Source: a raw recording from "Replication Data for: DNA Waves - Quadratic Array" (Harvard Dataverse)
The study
Cell-free polymer physics, with no cells or enzymes. The authors push solutions of purified, fluorescently stained DNA by pressure through a microfluidic channel holding a square array of fixed micropillars. DNA length (1 to about 166 kbp), concentration, buffer and pressure vary between recordings.

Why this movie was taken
It is one of many recordings, made to compare how the DNA is distributed in the array under different conditions. Here the DNA is 1 kbp at 422 ng/µL in 5x TE with beta-mercaptoethanol (inferred 3%), at a nominal 500 mbar; when pressure was switched on or off is unknown. Widefield fluorescence, 10x, mid-array (inferred). Grey is DNA-bound dye (YOYO-1 per the paper); brightness roughly follows local DNA amount and illumination. Pillars (pitch about 18 µm) and walls are dark. About 1.60 µm per pixel (inferred). Single panel, 225 consecutive raw frames, 21.0 ms apart, 19 ms exposure, covering 27.62 to 32.33 s of a 60 s recording. Contrast is fixed within this movie, so brightness cannot be compared with other movies. Single molecules are not resolved, flow direction is not recorded, and fluid can pass several pillars between frames. The excerpt was not chosen for its content and may be uneventful.

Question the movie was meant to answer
Under these conditions, how is DNA fluorescence distributed among the pillars, and does that distribution change over time?

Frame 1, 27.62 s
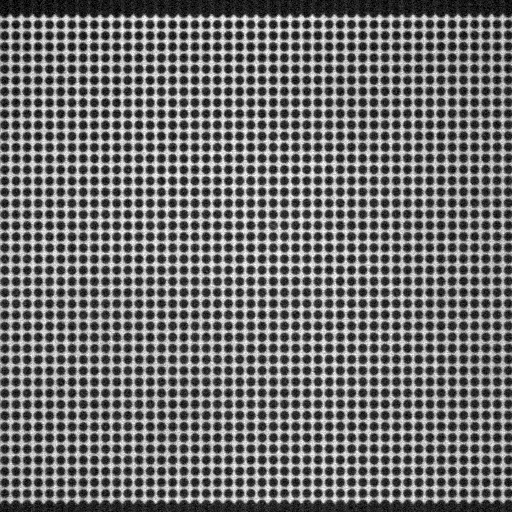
Short, purified DNA fills the spaces of a square lattice of fixed pillars, with no cells or enzymes to act on it. At 1 kbp each molecule has a contour of about 0.34 µm, only a few times the stiffness length of double-stranded DNA, so it behaves more like a bent rod than a large coil. From standard estimates, 422 ng/µL lies somewhat below the concentration at which such molecules begin to overlap, and each should regain its relaxed shape within about a millisecond. Under pressure, flow repeatedly shears and stretches DNA as it squeezes between pillars. In other work, long DNA at high concentration stores enough elastic stress under such flow to become unevenly distributed, forming vortices and travelling waves [PMC10603618, PMC10893274]. This recording probes whether short DNA does anything similar at a nominal 500 mbar.

At present the DNA looks evenly spread: YOYO-1 signal fills the interstices up to both side walls, with no obvious depleted zone or DNA piled against one side of the pillars. Set against the same array and solution at 50 mbar, however, it is weakly uneven across the channel: the lanes of interstices next to the two walls carry about 7 to 8% more signal, and lanes a few pillars in from one wall about 3% less. The open spaces between four pillars look brighter than the narrow gaps, probably because optical blur mixes in the dark pillars. A single frame cannot show whether the solution is flowing.

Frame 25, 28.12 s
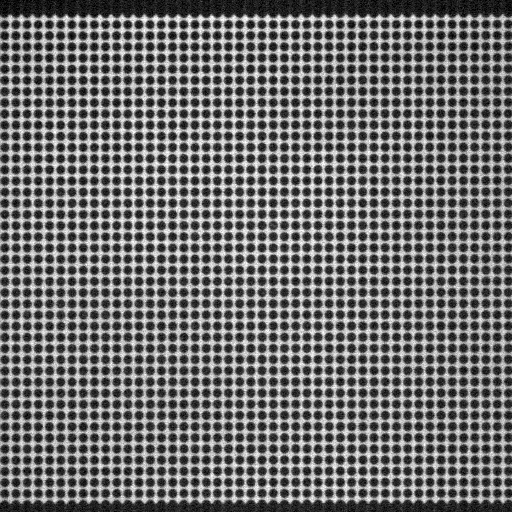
The DNA keeps the spread it had over this half second: no depleted patch, dense band or travelling front appears between the pillars, and the signal still reaches both side walls. The faint dimming toward one end of the field stays in place and recurs in recordings of the same array at other pressures, so it is uneven illumination rather than a difference in DNA amount.

Diffusion is probably not what keeps the solution so nearly even. From typical values for 1 kbp DNA, several µm²/s, a molecule would need tens of seconds to wander one pillar pitch, so a concentration wave several pillars wide could not fade by diffusion within this interval. For the same reason, the weak differences between lanes across the channel would persist once formed. More likely nothing is sorting the DNA strongly: if the solution is flowing, such short molecules would relax too fast to store much elastic stress. Still fluid would look the same, so these frames do not test that explanation.

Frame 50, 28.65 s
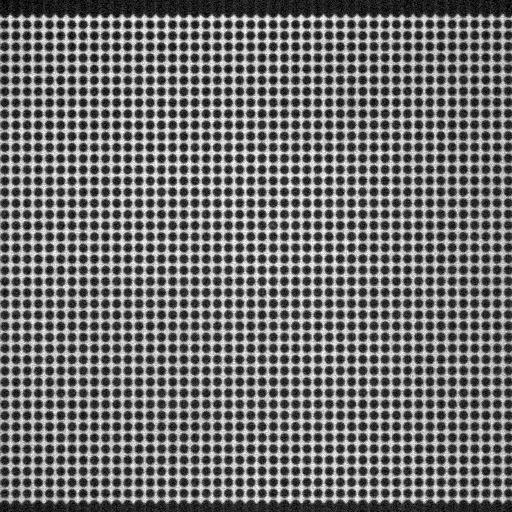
The DNA distribution did not visibly change over this half second: the interstices stay evenly filled, and no depleted zone, band or front forms or passes. Small brightness differences between frames are no larger than the noise.

The evenness constrains two kinds of pattern differently. DNA trapped in, or excluded from, vortices anchored beside pillars would stay in place and survive averaging over the 19 ms exposure, yet no side of the pillars looks consistently richer or poorer in DNA at this resolution. A broad wave spanning many pillars should also show. Finer clumps carried past several pillars during one exposure would be smeared out, so these frames cannot exclude them. The result still fits short, quickly relaxing molecules storing too little elastic stress to be sorted, but nothing here shows whether the solution is moving.

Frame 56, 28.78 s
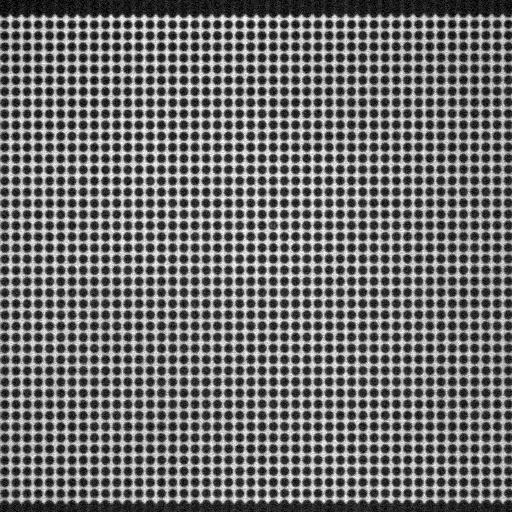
The DNA distribution did not visibly change: across these 0.13 s the short molecules still fill the interstices evenly, and no depleted patch, dense band or front appears even briefly. Differences between neighbouring frames look like noise.

Each 19 ms exposure covers nearly all of the 21 ms frame interval, so a broad rearrangement could hardly have come and gone between exposures. The molecules themselves probably relax in about a millisecond or less, however, so any stretching and recoil as they pass through the gaps would be averaged many times within one frame. The steady image therefore says that no lasting redistribution builds up across the pillars, but not whether individual molecules are being deformed. Weak elastic stress remains the likely explanation if the solution is flowing, and stationary fluid is still not excluded.

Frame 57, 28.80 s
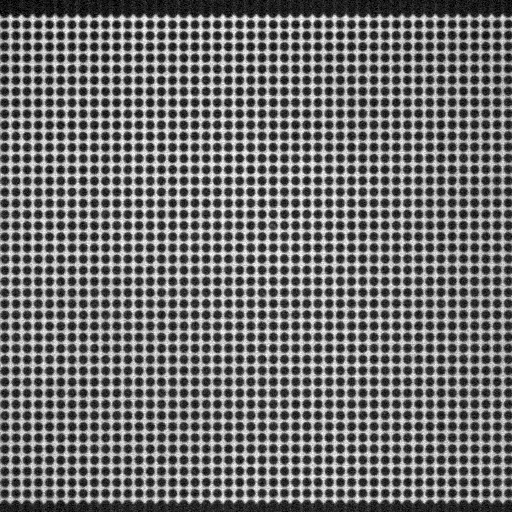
The DNA distribution did not visibly change over this single 21 ms step: the short molecules still fill the interstices evenly, and the small brightness differences, even where the two frames differ most, look like noise. Molecules this short would diffuse only about half a micrometre in that time, so diffusion alone could not have visibly altered the pattern. Only flow could do so this quickly, and it would show only if it carried uneven DNA.

One pillar near mid-array looks slightly less dark than its neighbours in both frames. Because this faint signal stays with the pillar, it is probably a little stained DNA stuck to it or solution over a slightly short pillar, rather than a clump travelling with the solution. The surrounding spaces are not visibly richer or poorer in DNA, so it tells us nothing about flow-driven sorting, and whether the solution is moving remains open.

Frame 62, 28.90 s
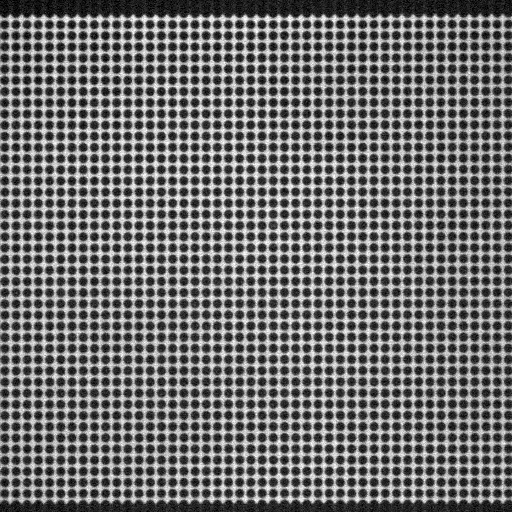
The DNA distribution did not visibly change over this 0.1 s: the short molecules still fill the interstices up to both side walls, and no depleted patch, dense band or front grows or travels among the pillars. Small brightness differences come and go between neighbouring frames without progressing in any direction, as expected of noise or slight illumination flicker rather than DNA being carried along.

The slightly less dark pillar near mid-array keeps its faint signal throughout, and the same pillar is less dark in recordings at other pressures. That favours a lasting pillar defect, or stained DNA firmly stuck there, over a passing clump. If the solution is flowing, this one odd pillar leaves no DNA-rich or DNA-poor wake among its neighbours. That fits molecules that probably relax too quickly to build lasting elastic stress, but still fluid would look the same.

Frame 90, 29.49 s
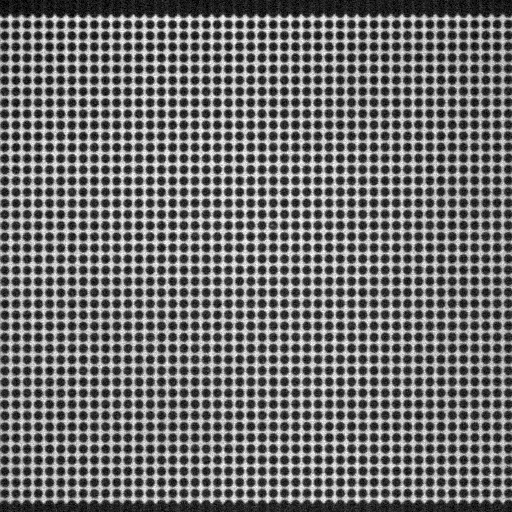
The DNA begins to shift very slightly across the channel, too little to see by eye. Averaged over many interstices, the quarter of the channel beside one side wall has gained about 0.1 to 0.2% of signal relative to the rest since the first half second. Otherwise the short molecules fill the interstices as before, with no depleted patch, dense band or front among the pillars, and the odd pillar near mid-array keeps its faint signal.

A shift this small could be DNA or a slow change in illumination, and these frames alone hardly separate them. The total YOYO-1 signal has fallen by no more than a few tenths of a percent in almost 2 s. Stained DNA that stayed in place could gradually bleach, whereas flow would replace it with fresh molecules. The recording at 50 mbar fades just as little, although flow there should be about ten times slower, so bleaching may simply be too slow to report flow. Whether the solution is moving is still not settled.

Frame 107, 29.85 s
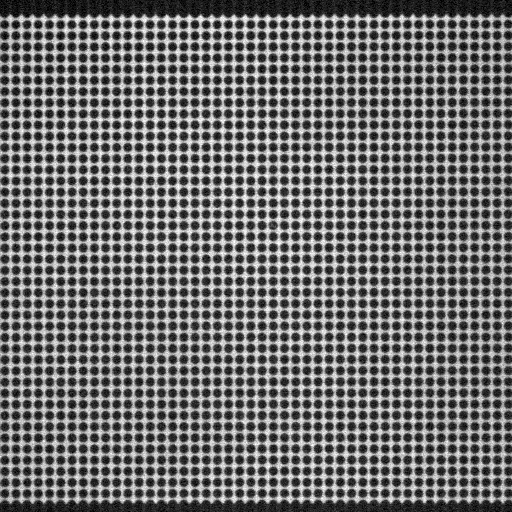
The DNA distribution did not visibly change over this 0.36 s: no depleted patch, dense band or front grows or travels among the pillars, and the frame-to-frame differences look like noise, apart from a brief dip of about 0.3% in the whole field that is probably lamp flicker. The odd pillar near mid-array keeps its faint signal.

The side walls offer one more place where sorting might show. In other work, long DNA flowing in channels drifts away from solid surfaces and leaves a DNA-poor layer several micrometres thick beside them. Here the opposite holds at the scale of whole interstices: compared with the same array at 50 mbar, the outermost lanes carry about 7 to 8% more YOYO-1 signal. No broad DNA-poor wall layer has formed, although one thinner than a micrometre or two would be hidden by blur. The extra DNA may have arrived along the walls from upstream or been sorted toward them; molecules this short should drift little by deforming, so the first seems likelier.

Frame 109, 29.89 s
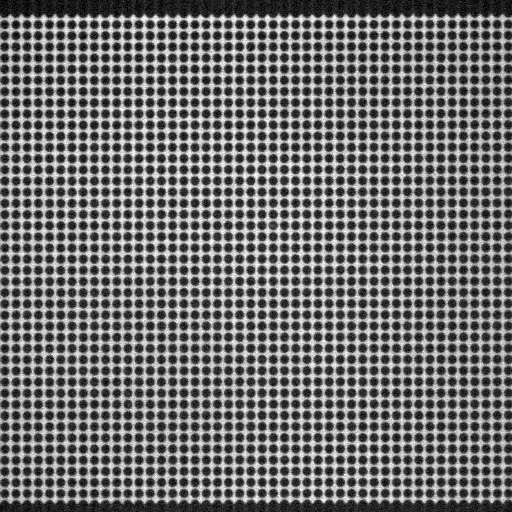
The DNA distribution did not visibly change over these 0.04 s: the differences between frames look like noise, and the odd pillar near mid-array keeps its faint signal.

The square lattice allows one further check. If pressure drives flow along the channel, fluid runs fast in the open lanes between pillar rows and slowly in the sheltered gaps between successive pillars of a row. DNA moving steadily from one region to the other would make gaps along one axis brighter than those along the other. The sheltered gaps are in fact about 9% brighter than the open-lane gaps. The same solution shows 8 to 10% at every pressure from 50 to 1000 mbar, however, with no trend, so the difference most likely comes from pillar shape or optics rather than DNA held in the sheltered gaps. Any exchange driven by flow is then no more than a percent or two. This again fits short molecules that probably store little elastic stress, but whether the solution is flowing remains open.

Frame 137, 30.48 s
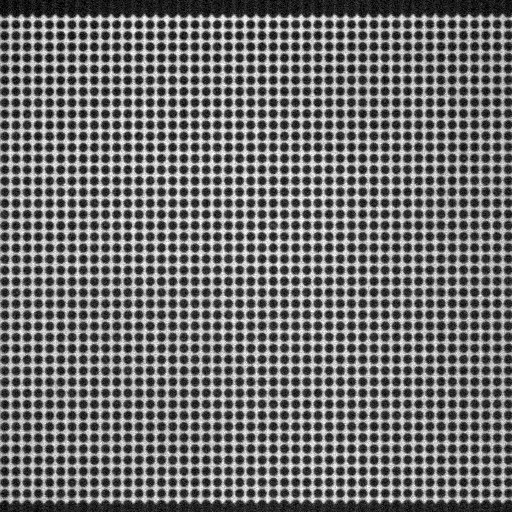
The DNA is shifting slowly across the channel, by far less than the eye can see. The quarter beside one side wall now holds about 0.3 to 0.35% more YOYO-1 signal, relative to the rest, than in the first half second. The gain is equal along the whole length of the field, while the pillars stay in place and in focus. Among the pillars no depleted patch, dense band or front grows or travels.

Such a shift would need flow. Over nearly 3 s diffusion moves these molecules only a few micrometres, so it could not enrich lanes more than 200 µm wide and 800 µm long in unison, whereas fluid carrying slightly different DNA amounts from upstream could change a whole lane within a second. A slow illumination change is the main alternative, but recordings of this array at 50 to 300 mbar show no such drift. The solution is therefore probably flowing. If so, it has had thousands of relaxation times in which to become unstable, and its failure to form waves or vortices fits weak elastic stress in short molecules.

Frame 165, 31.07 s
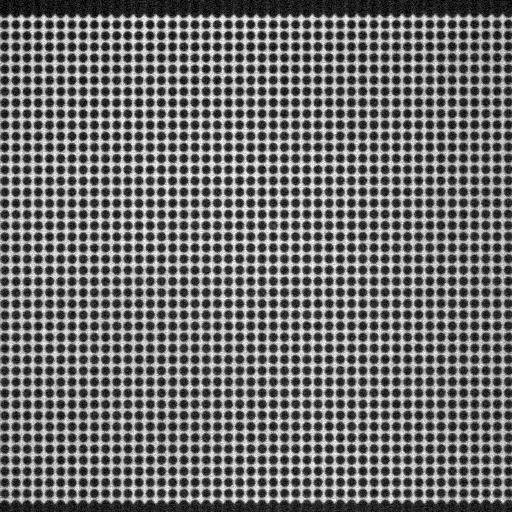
The slow shift across the channel continues, with the quarter beside one wall now about 0.4% richer relative to the rest than in the first half second. Nothing else changed over this 0.6 s: no depleted patch, dense band or front grows or travels among the pillars, and the odd pillar near mid-array keeps its faint signal.

The lack of any sharper pattern also says something about how the molecules interact. Long DNA at high concentration can entangle, so that stress is shared between chains and relaxes far more slowly than in a single molecule. At this length and concentration, estimated to be below overlap, neighbouring molecules probably cannot form such a network. Nor do they show signs of sticking together: no new bright clump lodges against a pillar or in a gap, though aggregates smaller than a micrometre or two could go unseen. Both points fit a solution with little elastic stress to sort it, in which DNA mostly follows the fluid.

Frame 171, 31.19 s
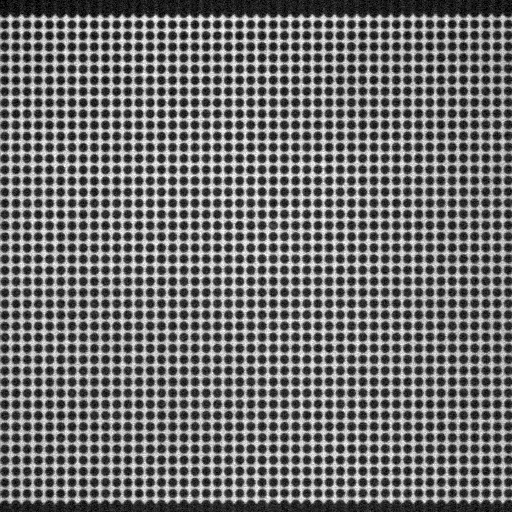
The DNA distribution did not visibly change over this 0.12 s: the short molecules still fill the interstices evenly, and no depleted patch, dense band or front grows or travels. Even where the frames differ most, the speckle reshuffles from frame to frame without drifting in any direction, as noise would.

One kind of sorting would escape this view. Widefield fluorescence adds up the YOYO-1 signal through much of the channel depth, so DNA shifting away from the floor and ceiling toward mid-depth could leave the brightness of each interstice nearly unchanged. The evenness therefore applies to how DNA is shared among the pillars, not to its arrangement along their height. Molecules this short probably deform too weakly to migrate far in that direction either, but these frames cannot test it, or show whether the solution is flowing.

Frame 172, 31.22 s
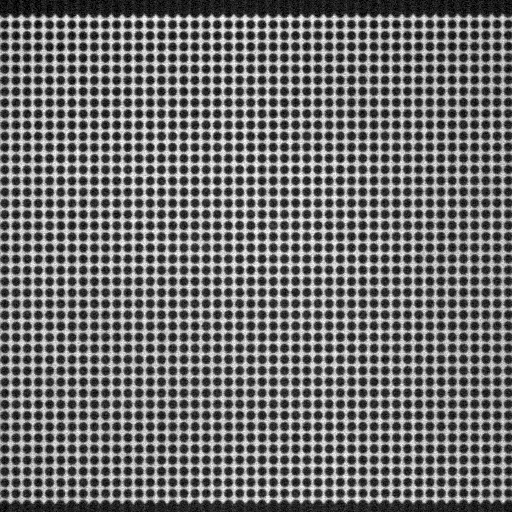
The DNA distribution did not visibly change over these few hundredths of a second: the speckle differs between frames without forming a depleted patch, dense band or front, as noise would.

That noise limits how weak a redistribution could be and still be noticed. The YOYO-1 signal of a single interstice varies by about 2% from frame to frame, so a slight enrichment confined to one or two interstices for one frame would be lost. By eye, even a broad shift can hide: the 0.4% gain beside one wall shows only when hundreds of interstices and many frames are averaged. The frames therefore argue against strong sorting, such as long DNA can show in other work, but not against very weak or slow redistribution. Low elastic stress in these short molecules remains the likely reason that nothing stronger appears, if, as the slow lane-wide shift suggests, the solution is flowing.

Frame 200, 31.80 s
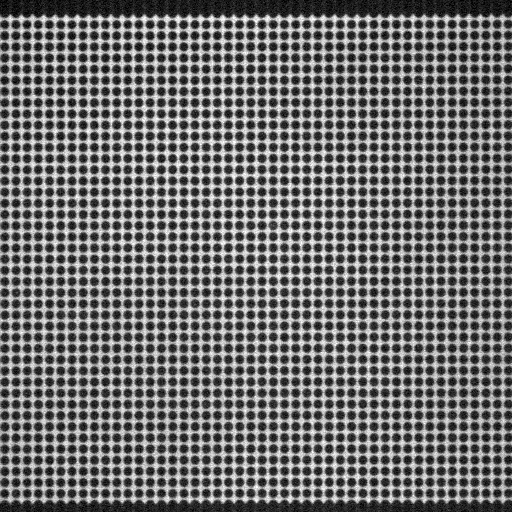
The slow shift across the channel reaches about 0.45 to 0.5% beside one wall, relative to the rest, since the first half second, still far too weak to see in a single frame. No depleted patch, dense band or front grows or travels among the pillars over this 0.6 s, and other frame-to-frame differences look like noise.

Fast relaxation alone may be too simple an explanation for the lack of waves. With a relaxation time near a millisecond, flow of a few millimetres per second through these narrow gaps could shear the molecules about as fast as they relax, and that speed is plausible if fluid passes several pillars per frame. Limited reach is probably as important: a relaxed 1 kbp molecule already spans roughly half its contour length, so it can extend only about twofold, and even fully extended it covers about a fiftieth of a pillar pitch. In related arrays, DNA shorter than the spacing between pillar rows formed no waves [PMC10893274]. Flow might therefore align these molecules without sorting them strongly. Alignment cannot be seen here.

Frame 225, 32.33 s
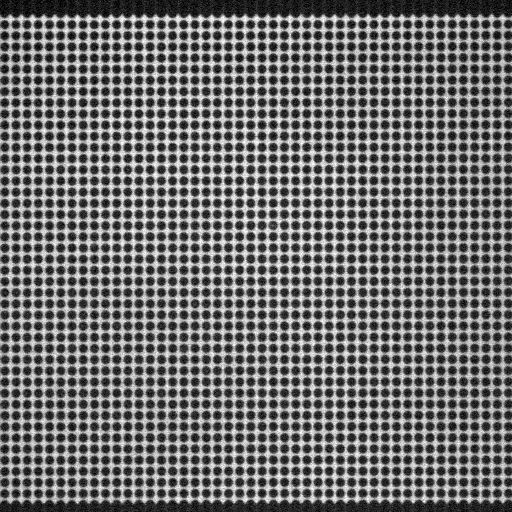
The DNA distribution did not visibly change over this last half second, and the slow gain beside one wall has levelled off within error. No depleted patch, dense band or front grows or travels among the pillars, and the odd pillar near mid-array keeps its faint signal.

Across the whole 4.7 s, then, 1 kbp DNA stays nearly evenly shared around the pillars, with no waves or vortices, but not perfectly still or level across the channel. Compared with the same solution at 50 mbar, lanes beside both walls are 7 to 8% richer, and the quarter beside one wall gained almost 0.5% relative to the rest. Because that change runs in straight lanes along the channel, it probably marks flowing solution whose DNA content varies slightly from lane to lane, with diffusion too slow to level it. The likeliest reason for no stronger pattern is that molecules this short, too dilute to entangle, relax quickly, stretch only about twofold and cannot reach from pillar to pillar. Tracer particles would confirm the flow, and longer DNA at matched concentration and pressure would test the role of length.

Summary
Purified 1 kbp DNA fills the spaces among fixed pillars, with no cells or enzymes acting on it. Each molecule is only a few stiffness lengths long, so it resembles a bent rod more than a large coil. At 422 ng/µL the molecules are estimated to lie below overlap, so they should not entangle. Pressure-driven flow would shear them in the narrow gaps, but they probably relax within about a millisecond and can extend only about twofold. In other work, long, concentrated DNA forms vortices and waves under such flow, whereas DNA shorter than the spacing between pillar rows forms no waves [PMC10603618, PMC10893274].

Here, from 27.62 to 32.33 s, no depleted zone, dense front or vortex appeared among the pillars. Two weak patterns did exist, both too faint to see by eye. Compared with the same solution at 50 mbar, lanes beside the two side walls carried about 7 to 8% more YOYO-1 signal and lanes a few pillars in from one wall about 3% less. The quarter beside one wall also gained almost 0.5% relative to the rest, mostly between about 28.7 and 31.8 s. That gain was equal along the whole field, which diffusion could not achieve, so the solution was probably flowing along the channel.

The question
DNA fluorescence is distributed nearly evenly among the pillars, with differences of several percent between lanes across the channel and no sorting visible around individual pillars. It did not visibly change over 4.7 s, but averaging many interstices shows the slow shift of almost 0.5% toward one wall. The frames at 27.62, 28.80, 29.85, 31.19 and 32.33 s show the lack of any strong pattern. For this excerpt the movie answers clearly at the scale of whole interstices: there were no waves or vortices. It answers only partly for finer patterns, because one interstice varies by about 2% from noise in each frame, small moving clumps would smear during the 19 ms exposure, and shifts along the channel depth would be summed together. It does not show why DNA differs between lanes, nor what happened in the rest of the 60 s recording.

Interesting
First, one side of the channel slowly gained DNA signal in unison along its length. Flow may have brought slightly richer solution from upstream, or the molecules may have been sorted across the channel; slow illumination change is less likely, since recordings at 50 to 300 mbar lack the drift and the one at 1000 mbar shows a larger, lane-shaped one. I am confident of the change, and moderately confident that it reports flow. Tracer beads and imaging nearer the inlet would separate these causes.

Second, the outermost lanes are richer, not poorer, in DNA than at 50 mbar, unlike the DNA-poor wall layers known for long DNA. The excess may be inherited from the inlet. I am confident that no broad depleted layer exists, but not about the cause, and the 50 mbar recording may itself be slightly uneven. Repeating the pressures in random order with freshly mixed solution would test it.

Third, one pillar near mid-array is less dark than its neighbours in every frame, and the same pillar stands out at 50 and 1000 mbar. The signal clearly belongs to the pillar. Stained DNA may have stuck there, or the pillar may be defective. Rinsing with dye-free buffer and imaging at higher magnification would separate these.

